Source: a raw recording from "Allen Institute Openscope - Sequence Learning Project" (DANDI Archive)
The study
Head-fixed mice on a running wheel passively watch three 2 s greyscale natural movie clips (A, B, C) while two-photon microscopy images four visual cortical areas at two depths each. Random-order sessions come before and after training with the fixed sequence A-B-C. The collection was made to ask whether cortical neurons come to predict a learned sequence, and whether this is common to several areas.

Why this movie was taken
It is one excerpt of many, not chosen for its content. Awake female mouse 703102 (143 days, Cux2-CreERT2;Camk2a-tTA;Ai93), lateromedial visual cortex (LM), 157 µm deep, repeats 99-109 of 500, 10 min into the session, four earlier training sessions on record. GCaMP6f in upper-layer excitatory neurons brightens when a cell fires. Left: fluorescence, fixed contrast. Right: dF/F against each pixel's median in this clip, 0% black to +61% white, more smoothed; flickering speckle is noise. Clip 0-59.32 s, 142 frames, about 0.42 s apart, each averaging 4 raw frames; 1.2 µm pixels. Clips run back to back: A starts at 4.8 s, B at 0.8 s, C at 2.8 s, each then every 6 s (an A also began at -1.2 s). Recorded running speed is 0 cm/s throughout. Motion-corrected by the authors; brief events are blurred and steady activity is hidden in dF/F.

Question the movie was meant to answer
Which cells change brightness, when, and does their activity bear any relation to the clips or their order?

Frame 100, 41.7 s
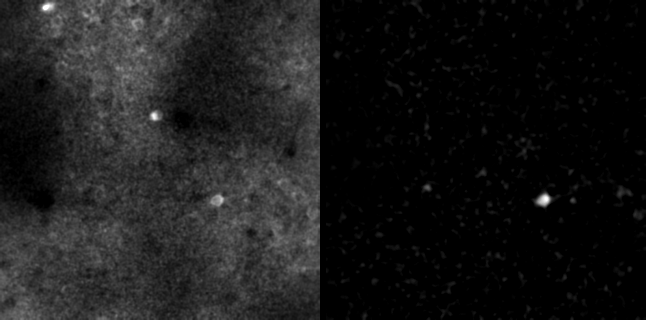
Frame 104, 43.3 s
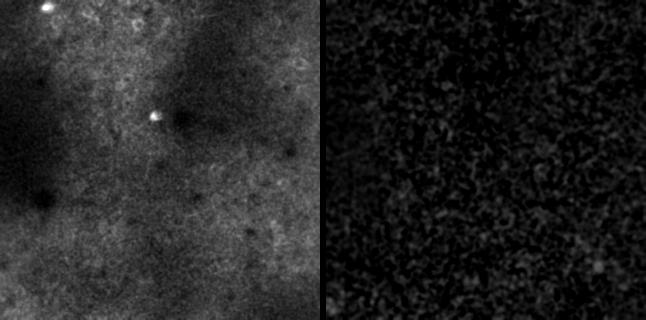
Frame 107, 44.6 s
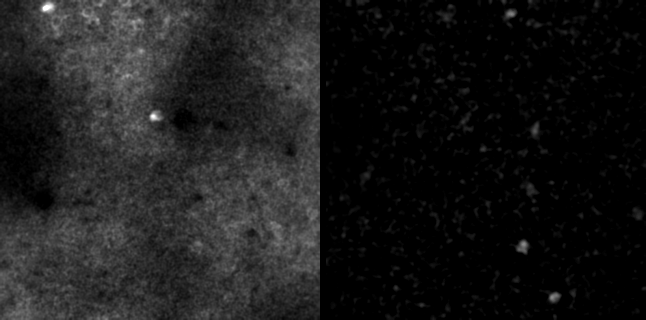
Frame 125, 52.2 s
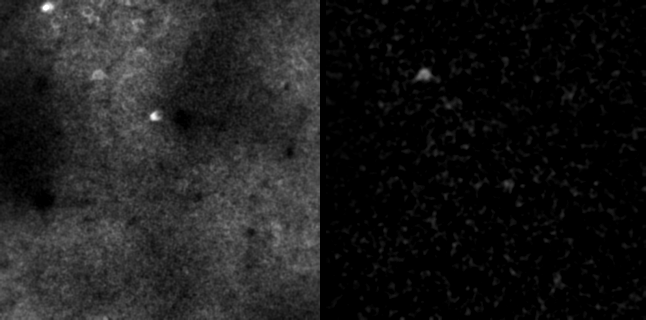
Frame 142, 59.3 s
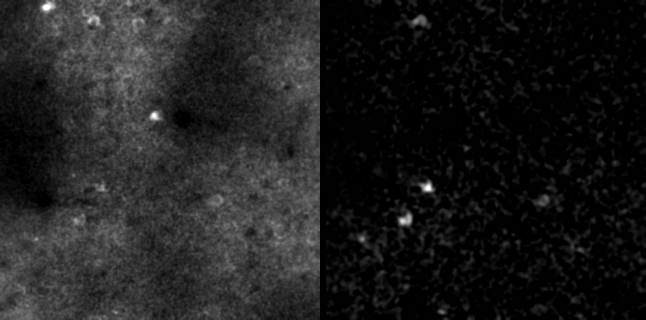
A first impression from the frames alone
A highly reliable neuron stops responding after seven consecutive Cs. This soma fires about 1 s into each of the first seven Cs, the last at 40.0-40.4 s, then stays near its median in the Cs at 44.8, 50.8 and 56.8 s. Cells around it, including one about 20 µm away, still respond, and the late-C ring is strong in two of those three Cs. The change is step-like and cell-specific, which fits poorly with bleaching or a general loss of drive. It could be selective adaptation, local inhibition or a changed recurrent state. A small compact profile may be only the edge of a soma, so a few µm of axial shift is the main rival. Seven responses then three failures could also be chance if reliability is below 1.

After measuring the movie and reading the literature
Reliable movie-responsive neuron falls silent for three repeats
A mouse visual-cortex neuron that answered the same moment of one film clip in 18 of 18 showings sampled about a week earlier, and in the first seven showings of this minute, gave no detectable answer to the last three, although the image had not visibly shifted; some other cells tuned to that clip weakened too.

What cannot be tested comes first: gaze, pupil and the other repeats of this session are not in the excerpt, so the cause and duration of the silence are unknown. And the test for cell-specificity came out partly against it.

The neuron sits in the upper layers of LM and fires about 1 s into clip C and at no other time in the minute. In the first seven Cs it brightens by 74-151%; in the last three it does nothing (0.02-0.06 against noise of 0.047), with any residual below about 10%. The observation is confirmed: 7 of 7, then 0 of 3.

The reader's main worry was a small axial movement. Baseline structure before and after the stop agrees as well as two early parts agree with each other. Inside the silent response windows, with the cell masked, it is as sharp as in the others. The same field was found in two earlier sessions. There the surroundings match the present image less well (0.77-0.82), yet the cell, matched by position and tuning, responds at full size. Optical loss is therefore unlikely.

Low reliability is unlikely too. The cell answered 8 of 8 Cs nine days earlier, in random order while the mouse ran, and 10 of 10 seven days earlier in fixed order. With seven here that is 25 of 25 before the misses, making three misses improbable at a fixed rate (about 0.01 after allowing for cells scanned, assuming stationarity across days). These sessions also show that it does not need the A-B-C order to fire.

The reader called the change cell-specific. That holds only in part. Other cells still fire, but of seven others tuned to mid or late C, five are weaker in the same three cycles (p=0.003 to 0.025, subset chosen afterwards), whereas 18 cells tuned to other times show no mean change. No other strong cell falls silent completely. A C-related drop in drive, deepest in this cell, now fits better than a wholly private switch. A gaze change or clip-specific adaptation could produce it; gradual adaptation fits poorly, since the seventh response was as large as the first and later repeats in an earlier session were all answered.

Switching cells are not in significant excess (2 of 27, p=0.11). One cell in another mouse, picked by eye, goes on, off, on.

The nearest paper opened, PMC8397750, already describes precisely timed movie responses with unstable gain. What remains new is one abrupt example in LM within a minute. The excerpt's averaging and smoothing could not have produced it, but its ten repeats cannot say whether the cell ever came back.

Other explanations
1. Axial shift (first reader's main rival), 3%. FOR: small profile without a clear baseline ring. AGAINST: focus measures above, including inside the silent windows; full-size responses in sessions whose local image correlates only 0.77-0.82 with this one.
2. Independent failures at fixed reliability, 3%. FOR: 7/10 alone allows it, and cells switching like this are not in significant excess here (2 of 27 against 0.59 expected, p=0.11). AGAINST: 18/18 elsewhere.
3. Gaze shift, about 35% as cause. FOR: it would weaken cells tuned to the same clip segment together, as 5 of 7 did; it leaves some untouched. AGAINST: a lasting shift should also alter cells tuned to A and B, whose mean did not change (p=0.49; a signed mean would miss mixed gains and losses). The unsigned all-cell split was p=0.24 at this point. Not testable here.
4. Arousal drop, about 15%. FOR: 18 of 26 other cells are lower late (p=0.06-0.09). AGAINST: no change outside C; wheel speed 0 throughout.
5. Clip-specific adaptation, about 15%. FOR: the weakening is confined to C-tuned cells. AGAINST: no gradual decline (seventh response 1.08), about 100 repeats had already passed, and 10/10 at repeats 317-327 of an earlier session.
6. Private gain change or local inhibition, about 30%: fits the depth of the silence, weakened by the shared decline.
7. Bleaching or indicator failure, under 1%: baseline flat.

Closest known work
Nearest: PMC8397750 (passages opened; Xia et al. 2021), mouse V1 L2/3: responses to repeated natural movies are precisely timed episodes; responses vary largely stochastically across trials in a session and episode gain changes across weeks. Same: timing fixed, gain lost. Differs: V1 not LM; weeks; no abrupt silence of a near-100% reliable cell within a minute in the passages read.
PMC8397766 (passages opened; Marks and Goard 2021): movie-response drift over weeks in V1, said not to be explained by eye movement or arousal. Differs in timescale and area.
PMC9481246 (passages opened): similarity between movie repeats depends on behavioural state. Same: repeat-to-repeat change; differs: population Neuropixels measure. Supports rival 4 in general.
PMC9731438 (passages opened): dropout-like turnover over days in mouse visual cortex; mentions within-session drift reported in the same data elsewhere, which I did not open.
PMC4534383 (not opened, abstract): shared gain and offset variability. PMC10849505 (not opened, abstracts): V1 changes over multi-day sequence learning.
Left as new: only the single example, its abruptness and its contrast with 18/18 earlier responses.

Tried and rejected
Axial or lateral shift, bleaching, saturation and repeated frames: none explains the loss; clipping affects only the third response. Averaging of 4 raw frames, smoothing and the dF/F display cannot remove a transient of about 100% in three trials but keep it in seven; measurements used the fluorescence panel. Excerpting matters: it shows only ten Cs, so duration is unknown and the 7-then-3 pattern was noticed after the fact.
Rejected from my first draft: that 25 of 25 showings came from a week earlier (it is 18 earlier plus 7 here), and that the loss was mainly cell-specific (a check weakens this). A population-wide tendency to switch was not established: p=0.11. Cycle-to-cycle autocorrelation excluding this cell is 0.04 against a null of -0.11 (p=0.02; p=0.03 after removing the shared mean); it is clear in this movie, borderline in rec_16015050 (p=0.047) and absent in rec_16015722 (p=0.20).

